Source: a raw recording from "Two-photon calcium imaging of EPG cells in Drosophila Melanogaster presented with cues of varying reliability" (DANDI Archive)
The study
The authors image EPG (head-direction, or compass) neurons in Drosophila given direction cues of varying reliability, to ask how cue reliability shapes the head-direction signal and how cues are combined and learned.

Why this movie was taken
It is one of many recordings, not chosen for its content. A head-fixed adult female (fly 47, 60D05/GCaMP7f) walks on an air-supported ball. Wind is the only direction cue, in closed loop (it moves with the fly's turns), after a block pairing stripe and wind. EPG axons tile the protocerebral bridge, which runs across the frame; each half maps the full circle of directions. GCaMP7f brightens with calcium. Top: fluorescence, mean of 12 planes. Bottom: rise above each pixel's 20th percentile in the clip, more smoothed; leftover brain movement also shows there. 183 frames over 0-59.5 s, about 0.33 s apart, each averaging 3 volumes; rigid in-plane motion correction, fixed contrast, possibly rotated or mirrored, no scale. Cumulative heading on the ball, sampled every 1.5 s: 0 to -95° by 3 s; near -93 to -100° until 25.5 s; -106° at 28.5 s to 74° at 33 s; about 71° until 39 s; then smaller turns back and forth, to -1° at 58.5 s.

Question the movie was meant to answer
How is EPG activity distributed along the bridge over time, and does it relate to the fly's turning when wind is the only cue?

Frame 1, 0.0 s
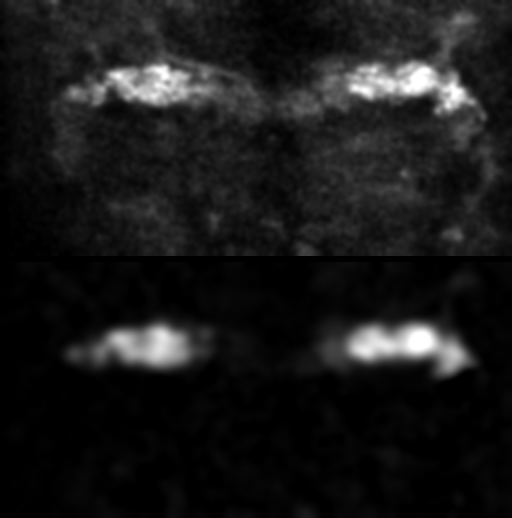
The EPG neurons are the fly's compass cells. Their dendrites fill wedges of the ring-shaped ellipsoid body, and each cell sends an axon to one glomerulus of the protocerebral bridge. Work in other flies shows that recurrent excitation, balanced by broad inhibition (partly from Delta7 neurons in the bridge), confines activity to one "bump" on the ring, which appears once in each half of the bridge. PEN neurons push the bump as the fly turns, while ring neurons carrying visual or wind-direction signals anchor it through adjustable inhibitory synapses. Here the stripe is gone, so the network must hold heading with wind and self-motion alone, and the question is whether the bump follows the fly's turns.

At the start, the compass is active and organised: GCaMP7f reports high calcium in one broad patch of axons per half, while the glomeruli beside the midline stay dim. One patch peaks near the middle of its half; the other is brighter, peaks farther out and continues toward the lateral tip. This fits one direction represented twice, in a bump several glomeruli wide. A single frame cannot show which direction that is, since the bump's offset from true heading differs between flies, nor whether it is already moving. The fly is about to turn about 95° within 3 s, an early test.

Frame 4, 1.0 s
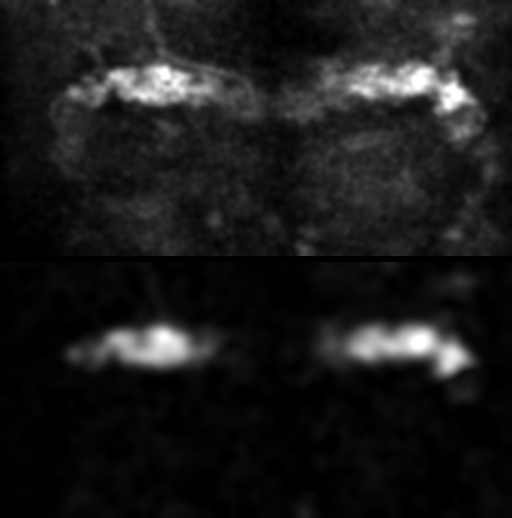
The bump has probably started to rotate, though by less than its own width. In the brighter half, calcium rises step by step in the EPG axons at the lateral tip while axons on the midline side of the patch dim a little; the peak glomerulus stays the same. In the other half, the change is weaker: activity strengthens slightly on the side toward the midline. Both changes run the same way along the bridge, as expected if one direction signal is moving, since the two halves carry the map in the same order.

In other flies, turning makes PEN neurons on one side of the bridge more active, and their offset projections to the ellipsoid body excite EPG cells just ahead of the bump. That could be happening here, early in the fly's turn, but PEN cells are not imaged. GCaMP7f decay would keep the trailing axons bright. The faint signal just beyond the lateral tip could be another axon region or brain movement, so the shift remains tentative.

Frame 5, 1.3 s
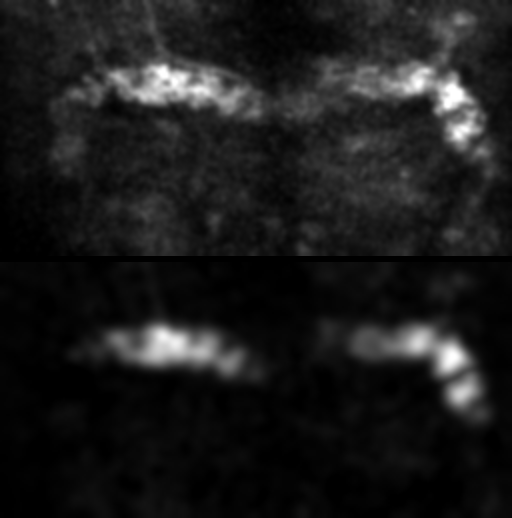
The compass bump is now clearly rotating. In the brighter half, the peak passes to the next EPG glomerulus toward the lateral end, and a glomerulus beyond it, nearly silent at 1.0 s, fills with calcium while those on the midline side dim. In the other half the brightest axons hardly shift, but activity recruits glomeruli toward the midline and fades at the lateral end. Glomeruli stay in place while activity passes between them, which argues against brain movement; the faint signal noted beyond the tip belonged to outer bridge glomeruli.

With about eight EPG glomeruli per half covering the circle, one step is roughly 45°, plausible within this 95° turn, though heading is sampled too coarsely to match it. Shifted PEN excitation probably recruits the leading EPG cells while inhibition, perhaps via Delta7, quiets the trailing ones. Wind may also contribute, since it moves with the turn.

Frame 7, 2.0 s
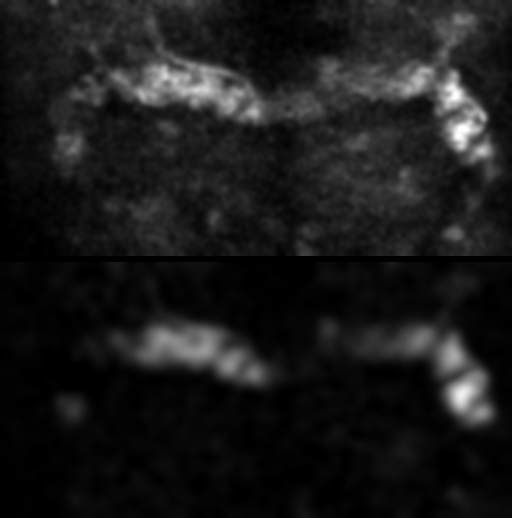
The compass bump keeps rotating the same way, with most of the handover done by 1.6 s and less by 2.0 s. In the brighter half, the peak passes to the next glomerulus toward the lateral tip, the outermost axons gain calcium and those on the midline side dim. In the other half, the former peak weakens while glomeruli toward the midline activate, leaving a lower, broader profile. A neurite along that half's upper edge also brightens, probably belonging to the newly recruited EPG cells.

By 2.0 s the leading edge may be starting to wrap round. The lateral-end glomerulus of the dimmer half, detached from the main patch, brightens steadily from near silence. Each half is a circle cut open, so activity leaving one end should re-enter at the other; a bump at one place on the ring thus looks split here. The brighter half does not yet show the matching re-entry: its midline glomerulus is barely above rest, and the faint spot left between there and the main patch is a remnant of the trailing flank, already active at 0 s. The re-entry in one half is still weak, so it needs confirmation.

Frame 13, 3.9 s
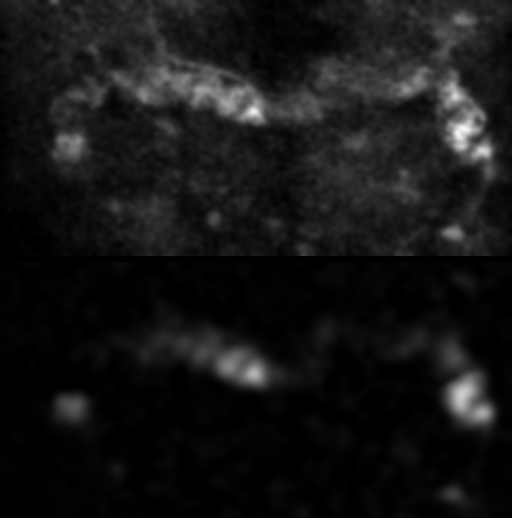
The compass bump finishes its shift and settles as the fly ends its turn, near -95° by 3 s. In the dimmer half, the calcium peak passes from the middle axons to the glomeruli nearer the midline by about 2.6-2.9 s, so the handover was less complete at 2.0 s than I said. In the other half the peak holds in the outer glomeruli. After 3 s neither peak moves on, while the trailing axons in both halves keep dimming and the bump narrows. That tail probably combines inhibition of the EPG cells left behind with slow GCaMP7f decay.

The lateral-end glomerulus of the dimmer half brightens until about 2.9 s and then stays lit, which strengthens the wrap-around reading there. In the other half the midline glomerulus gains only a little, so re-entry is not yet clear on that side. The timing fits a bump that follows turning, but cannot separate self-motion from wind, since both stop changing together. The size fits less well: the bump has moved about 115-155° along the ring, rather more than the fly's 95°, so it may be over-counting the turn, though the estimate depends on how unevenly bright glomeruli are weighted.

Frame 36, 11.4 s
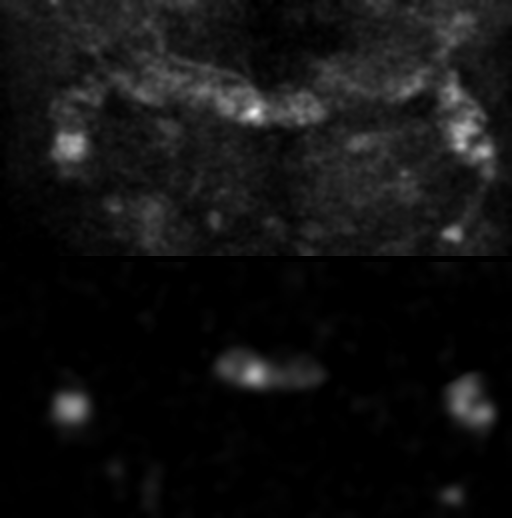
The compass takes a further step onward, of about one glomerulus, then holds nearly still. Between 5.2 and 6.5 s, EPG axons in the middle of the dimmer half lose their remaining calcium, while that half's lateral-end glomerulus brightens sharply. In the other half, the midline glomerulus lights up as axons on the midline side of the outer patch dim. Activity leaving one end of each half thus re-enters at the other, and now does so clearly in both halves, as expected for a ring cut open twice.

Sampled heading changes by only a few degrees, so no comparable turn explains this step. It takes the bump roughly 165-205° from its opening position, against a 95° turn, so its relation to heading has shifted by 70° or more. The bump may have drifted or been pulled toward a wind-anchored position, or a brief, quickly undone turn between samples was missed; in other flies the bump's relation to heading also slips, in darkness (PMC5440168).

From 6.5 to 11.4 s the peaks keep their place while the re-entered ends weaken, by about a third in one half and a half in the other, and the trailing side by only about 15%. Recurrent excitation probably sustains the pattern, with steady wind perhaps helping. The fading could reflect a slight retreat of the leading edge together with weaker drive if the fly is walking less, but walking speed is not given.

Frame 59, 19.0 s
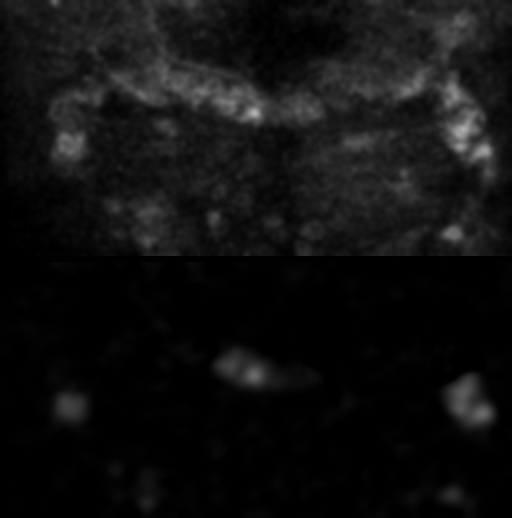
The compass holds its direction while the bump weakens further, consistent with the fly's nearly steady heading. The peak glomeruli do not change. The re-entered ends dim most (the lateral-end glomerulus of one half falls by half, the midline glomerulus of the other by more), and so does the axon patch nearest the midline in the first half. The rest of each patch loses only about 10-15%. That unevenness suggests a slight retreat of the bump, by less than one glomerulus. A retreat alone should brighten the trailing flank, however, and that flank stays near rest while total activity falls by almost a third, so weaker drive to the EPG cells probably contributes; bleaching alone would not spare one side.

Around 15 s the retreat briefly goes further: both re-entered ends drop while faint activity appears on the trailing side of each patch, then the earlier pattern is largely back by 16.3 s. Matching changes in both halves suggest a real wobble of the bump rather than brain movement, though it is weak. Its return fits a bump held by recurrent excitation, perhaps anchored by steady wind; a small, brief turn between heading samples could also explain it.

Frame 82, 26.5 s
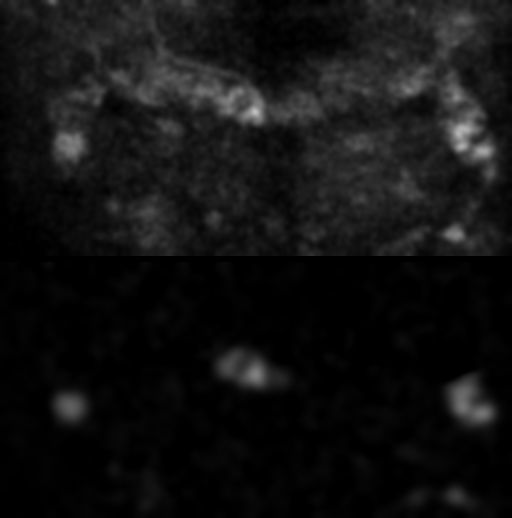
The compass holds its direction, and the slow retreat of the bump has stopped. The same EPG axons stay brightest in both halves through 26.5 s: those beside the midline in one half and the outer ones in the other. In the first half, the re-entered lateral-end glomerulus no longer fades and may even recover slightly. The faint midline signal in the other half only flickers, so the two ends do not change together as a further shift would require. One weak wobble toward the trailing side, like that at 15 s but only about 10°, passes at 23-25 s.

Sampled heading is nearly constant through 25.5 s, so a still bump is what a compass should show. GCaMP7f signal fades within seconds at most, so a pattern held since about 6.5 s must reflect continuing EPG activity, not leftover calcium signal. Recurrent excitation probably sustains it while inhibition keeps the other glomeruli quiet. In other flies the bump can persist in darkness but drifts, so this stability is compatible with anchoring by wind without showing it; only a turn can test that the bump still follows.

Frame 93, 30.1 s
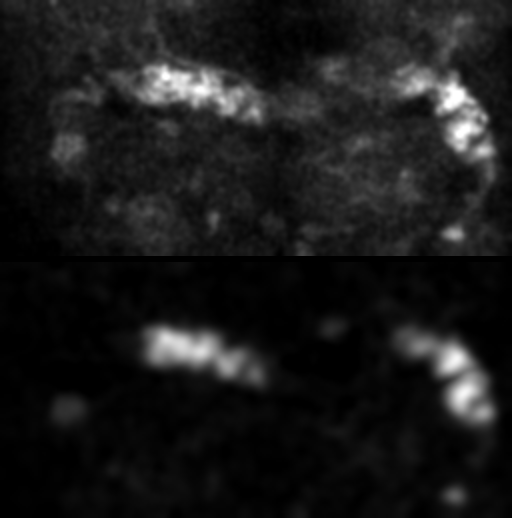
The fly's compass bump has started to swing back, opposite to its movement in the first turn. Until 29.4 s it only wobbled: a weak backward flicker at 27.8 s reversed by 28.1 s, then both re-entered ends strengthened to about 28.8 s, in keeping with heading edging to -106°. By 30.1 s, EPG axons in the middle of one half fill with calcium and become its peak, while the other half recruits glomeruli toward the midline, and both re-entered ends dim. The first turn was negative and this one is positive, so the reversal supports a bump that follows turning without the stripe. The size agrees too: the bump has swung back about 75-85°, while sampled heading turned 70° by 30.0 s.

The bump also becomes much brighter and wider, its total calcium roughly doubling within 1 s. In other flies EPG activity rises with movement, so stronger drive probably adds to PEN neurons on the opposite side pushing the bump. Slow GCaMP7f decay may keep trailing axons lit, but some outer axons brighten too, so decay alone is insufficient. Wind moves with the turn, so its share remains unresolved.

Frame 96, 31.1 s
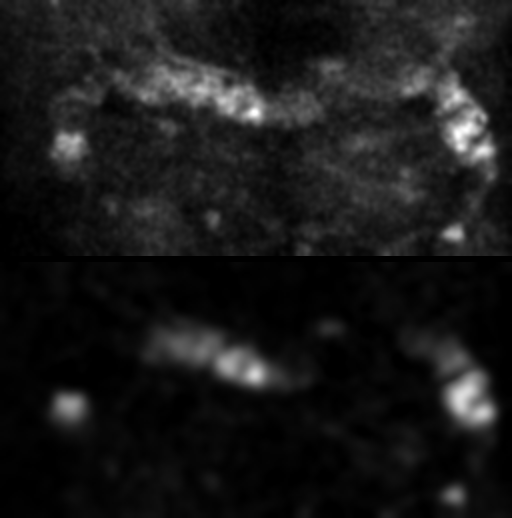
The compass bump reverses again, moving back the way it went during the first, negative turn. It barely changes until 30.4 s, then shifts quickly, by about 35-45°. In one half, the EPG axons in the middle lose calcium, the peak passes to glomeruli nearer the midline by 31.1 s, and the lateral-end glomerulus brightens again. In the other half, axons on the midline side dim while the outer ones stay bright. These matched changes argue against simple loss of drive or slow GCaMP7f decay, although the overall signal falls too.

Heading nets about 180° positive between 28.5 and 33 s, and rises between the samples at 30.0 and 31.5 s, so this direction is unexpected. It undoes about half of the backward swing seen at 30.1 s. The fly may have made a brief negative turn that the samples miss, or the bump may have slipped, perhaps pulled toward its earlier position by recurrent activity or by conflicting wind and self-motion input. Finer heading data would be needed to decide.

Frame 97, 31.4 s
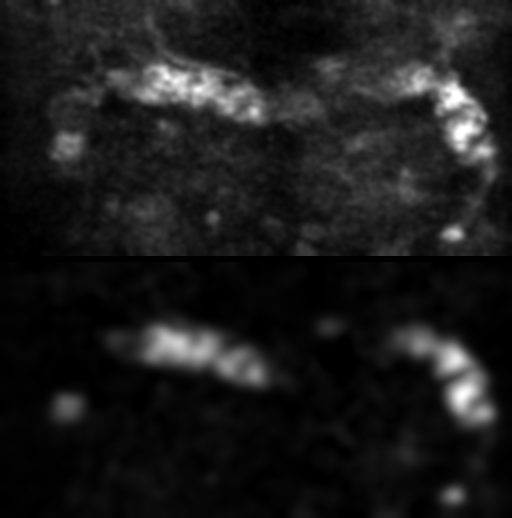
The compass bump swings back again within a single frame, in the same direction as at 30.1 s and opposite to the first, negative turn. In one half, EPG axons in the middle fill with calcium and retake the peak from those nearer the midline, which dim along with the re-entered lateral-end glomerulus. Weak activity also appears one step farther out. In the other half, calcium rises in glomeruli toward the midline while the outermost axons dim slightly. These matched, opposite changes within each half indicate rotation as well as the overall rise in activity.

This direction fits the large positive turn between 28.5 and 33 s, so the reversal at 31.1 s now looks like a short interruption, from either a brief counter-turn or a slip. PEN neurons driven by the turn probably recruit the leading EPG cells, perhaps with help from the shifting wind. The old peaks stay lit, partly from slow GCaMP7f decay, so the handover is incomplete, and whether it continues is the real test.

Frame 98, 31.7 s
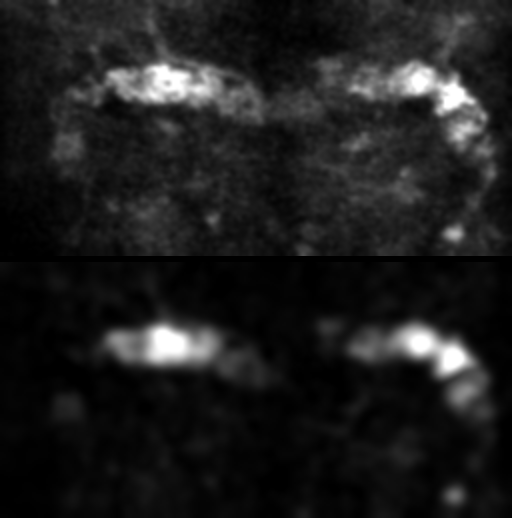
The compass bump carries on in the direction it took at 31.4 s, so the handover passes the test I set and fits the large positive turn. In the half where the middle EPG axons had retaken the peak, they brighten further, the next axons outward fill with calcium, and those nearest the midline lose most of theirs along with the re-entered lateral-end glomerulus. In the other half, the peak passes from the outer glomeruli to the two on their midline side, another toward the midline is recruited, and the outermost axons fade.

The shift is roughly one glomerulus, or about 45°, within 0.33 s, much faster than the average turn between heading samples, so the fly probably turned in a burst. PEN drive probably recruits the leading cells while inhibition silences the trailing ones; moving wind may help. The trailing axons dimmed so quickly that I overstated slow GCaMP7f decay at 31.4 s; continuing activity or averaging across the movement better explains the lit old peaks.

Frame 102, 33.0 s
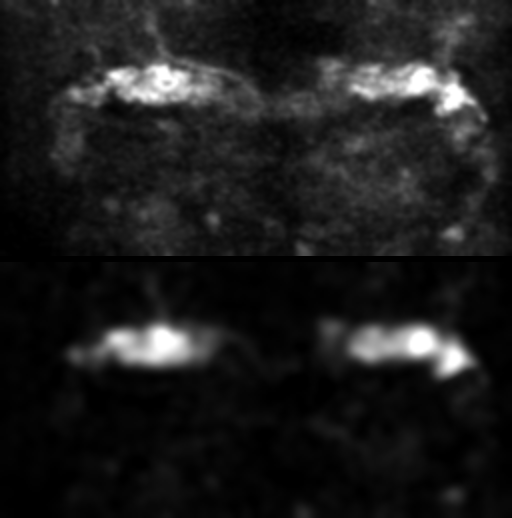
The compass bump keeps moving in the direction of the positive turn, but slowly, after the burst at 31.7 s. The same EPG axons stay brightest in both halves while the flanks change. In one half, the axons on the midline side of the patch dim, and calcium spreads to a glomerulus farther out. In the other, the glomerulus on the midline side of the two brightest fills mostly by 32.0 s, the one beyond it rises faintly, and the outer axons fall nearly silent by 33.0 s. The re-entered lateral-end glomerulus also goes dark, so the bump has left its long-held position.

Shifted PEN excitation probably still recruits the leading cells as inhibition quiets the trailing ones, with GCaMP7f decay stretching the fade. Counting the re-entered ends as part of it, the bump has moved about 150-180° since 28.8 s, close to the fly's turn of about 180°, so this turn was tracked at nearly full size despite the interruption at 31.1 s. Yet the bump is now almost exactly where it began at 0 s, while heading is about 70° away. The mismatch therefore dates from the first turn and the step at 5.2-6.5 s, when the bump moved too far, and this turn has carried it forward.

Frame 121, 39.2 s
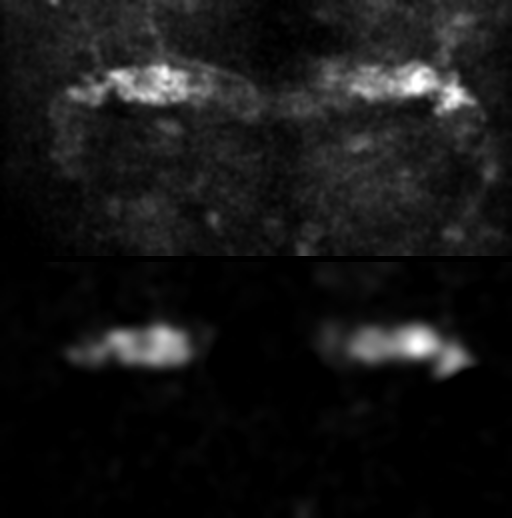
The compass bump stops and holds its new position while the fly keeps a nearly steady heading near 71°. The same EPG axons stay brightest in both halves, but the bump dims and narrows. The narrowing is mostly done by about 35 s, when the trailing side falls near rest: the axons toward the midline in one half, and the outer glomerulus beyond the bright patch in the other. The dimming goes on throughout, to roughly 60% of the 33.0 s total by 39.2 s, and the leading flanks, including the chain toward the lateral tip in the first half, lose least. As after the first turn, inhibition of the EPG cells left behind and decay of GCaMP7f probably trim the tail, while the continued dimming, too slow for the sensor alone, suggests weaker drive once turning ends.

The peaks do not move during six seconds of steady heading, as a compass should do. The bump therefore keeps the relation to heading it acquired after the first turn, about 70-80° away from the one at 0 s. Steady wind has not visibly pulled it back to that earlier relation, so either wind anchors weakly here or the new relation has itself become the anchored one.

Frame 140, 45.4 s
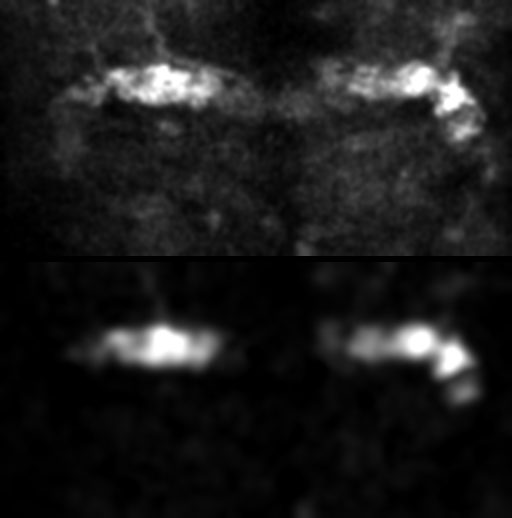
The compass brightens abruptly as the fly starts turning again, then makes brief swings in the direction it took during the first, negative turn. Just after 39.6 s EPG axons in both halves gain calcium together, raising the total by about 40% by 40.5 s with no shift of the bump. Sampled heading leaves its plateau at the same time, which fits stronger drive to the compass when the fly moves.

At 41.8-42.2 s the bump tilts by about half a glomerulus: in one half axons toward the midline fill as the lateral chain dims, in the other an outer glomerulus lights up. It springs back by 42.5 s, slightly past its start. Heading dips to 27° at 42.0 s between 58° and 52°, so a quick turn and counter-turn probably caused it. A second swing the same way begins at 45.1 s. By 45.4 s axons toward the midline fill and the lateral chain dims again, while in the other half the glomerulus just outside the peak brightens to match it, the next one outward lights up from near silence, and axons on the midline side weaken slightly. Matched changes in both halves point to rotation, by less than a glomerulus. PEN neurons responding to the negative turn probably drive it, since heading falls 40° between 43.5 and 45.0 s; over the whole interval, though, heading falls about 60° and the bump moves only about a third as far.

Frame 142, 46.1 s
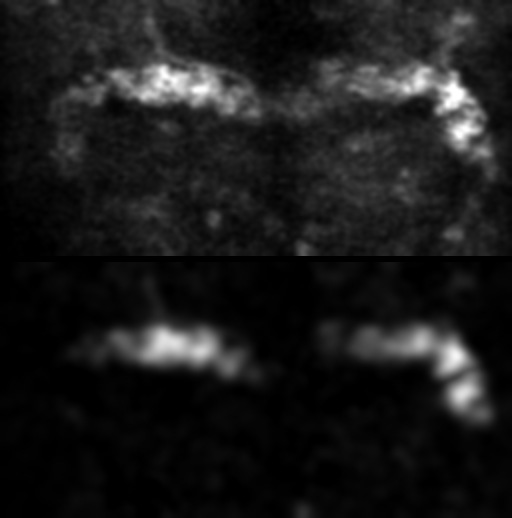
The compass bump keeps rotating in the direction of the first, negative turn, now by about one glomerulus since 45.4 s. In one half, the calcium peak passes to the next EPG glomerulus outward by 45.8 s. By 46.1 s the one beyond nearly matches it, and the outermost glomerulus fills from near silence, while axons toward the midline dim. In the other half, activity spreads into glomeruli beside the midline, silent at 45.4 s, and the old peak and its lateral flank weaken. The swing is larger than the one at 42 s and has so far lasted about 1 s, carrying the bump part of the way back toward its long-held position.

The peaks fall as new glomeruli join, leaving a lower, broader bump as at 2.0 s. Lingering calcium in the trailing axons, or averaging across fast movement, probably contributes. PEN neurons responding to a negative turn probably recruit the leading cells, perhaps with help from moving wind. About 45° in 0.7 s would suit a brisk turn, but sampled heading is the same, 12°, at 45.0 and 46.5 s, so any such turn must be brief; otherwise the bump has moved ahead of the fly.

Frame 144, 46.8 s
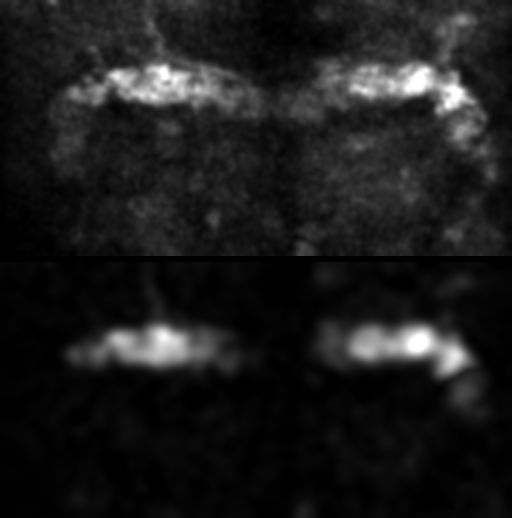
The compass bump reverses and moves in the direction it took during the positive turn, undoing most of the excursion seen at 46.1 s. In one half, the two outermost glomeruli lose most of their calcium, much of it by 46.4 s, while the peak passes back to the EPG axons on their midline side and the next glomerulus toward the midline fills. In the other half, the axons beside the midline dim and the chain toward the lateral tip lights up again. These matched changes amount to about one glomerulus, and the pace slows by 46.8 s.

The swing was thus a brief excursion, about 1.7 s from start to finish, that the network quickly reversed. The fly probably made a quick turn and counter-turn, with opposite sets of PEN neurons pushing the bump in succession, in keeping with the back-and-forth turning after 39 s and with sampled heading being the same before and after, at 45.0 and 46.5 s. A pull from the wind cue toward an anchored position could also restore the bump, and the heading given cannot separate the two.

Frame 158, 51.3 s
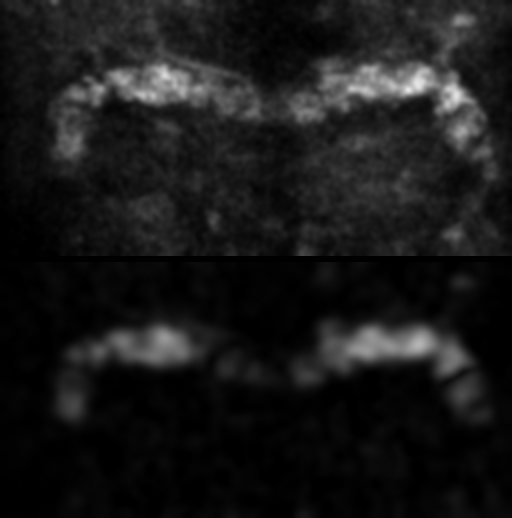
The compass bump loses its sharp focus by 51.3 s, after one more swing out and back. Until about 49.7 s it only flickers by a fraction of a glomerulus, as at 48.1 s. It then shifts in the direction of the first, negative turn: in one half the outer glomeruli fill and the peak moves outward by 50.7 s, while in the other, axons toward the midline brighten and the lateral chain dims. Sampled heading edges the same way, from 8° at 48.0 s to -8° at 51.0 s.

At 51.0 s the bump starts back, and by 51.3 s the peaks drop in both halves while calcium appears in the lateral-end glomerulus of one half and the midline glomerulus of the other. The lateral chain recovers and the other half's outer glomeruli dim, so the newly lit ends are probably the leading edge of a swing in the positive-turn direction; sampled heading rises by 40° between 51.0 and 52.5 s, in agreement. Nearly the whole ring is weakly active, and activity is spread more evenly around it than at any other time, while the total falls only slightly. A fast turn, blurred by volume averaging and GCaMP7f decay, is one cause, but the faster burst at 31.7 s did not scatter the bump like this. Briefly weaker inhibition, or a bump jumping between conflicting wind and self-motion inputs, is also possible.

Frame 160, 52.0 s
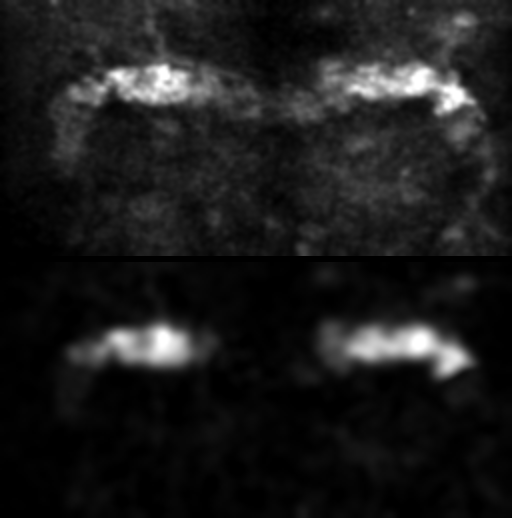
The compass bump re-forms sharply near where it was before it blurred, so the network regains one direction within about 0.7 s. It first completes a small swing in the direction of the positive turn: at 51.7 s the leading flank is at its strongest, with the lateral chain lit in one half and the glomeruli on the midline side of the peak in the other, while the trailing outer glomeruli fade. By 52.0 s those flanks weaken again, the ends go nearly dark, and the surviving patches brighten strongly. This pattern of the strong growing while the weak fade fits recurrent excitation and broad inhibition, perhaps via Delta7, restoring competition among EPG cells.

The newly lit ends never became peaks, so a negative rotation continuing round the ring is ruled out. The swing matches the direction of the fly's turn, since sampled heading goes from -8° at 51.0 s to 32° at 52.5 s, but not its lasting size: by 52.0 s the bump springs back to about its place before the swings, with the outer glomerulus beside one peak filling again, while heading stays displaced. A quick turn therefore explains the direction of the movement, but weakened inhibition or conflicting inputs may still have helped scatter the bump and reset it.

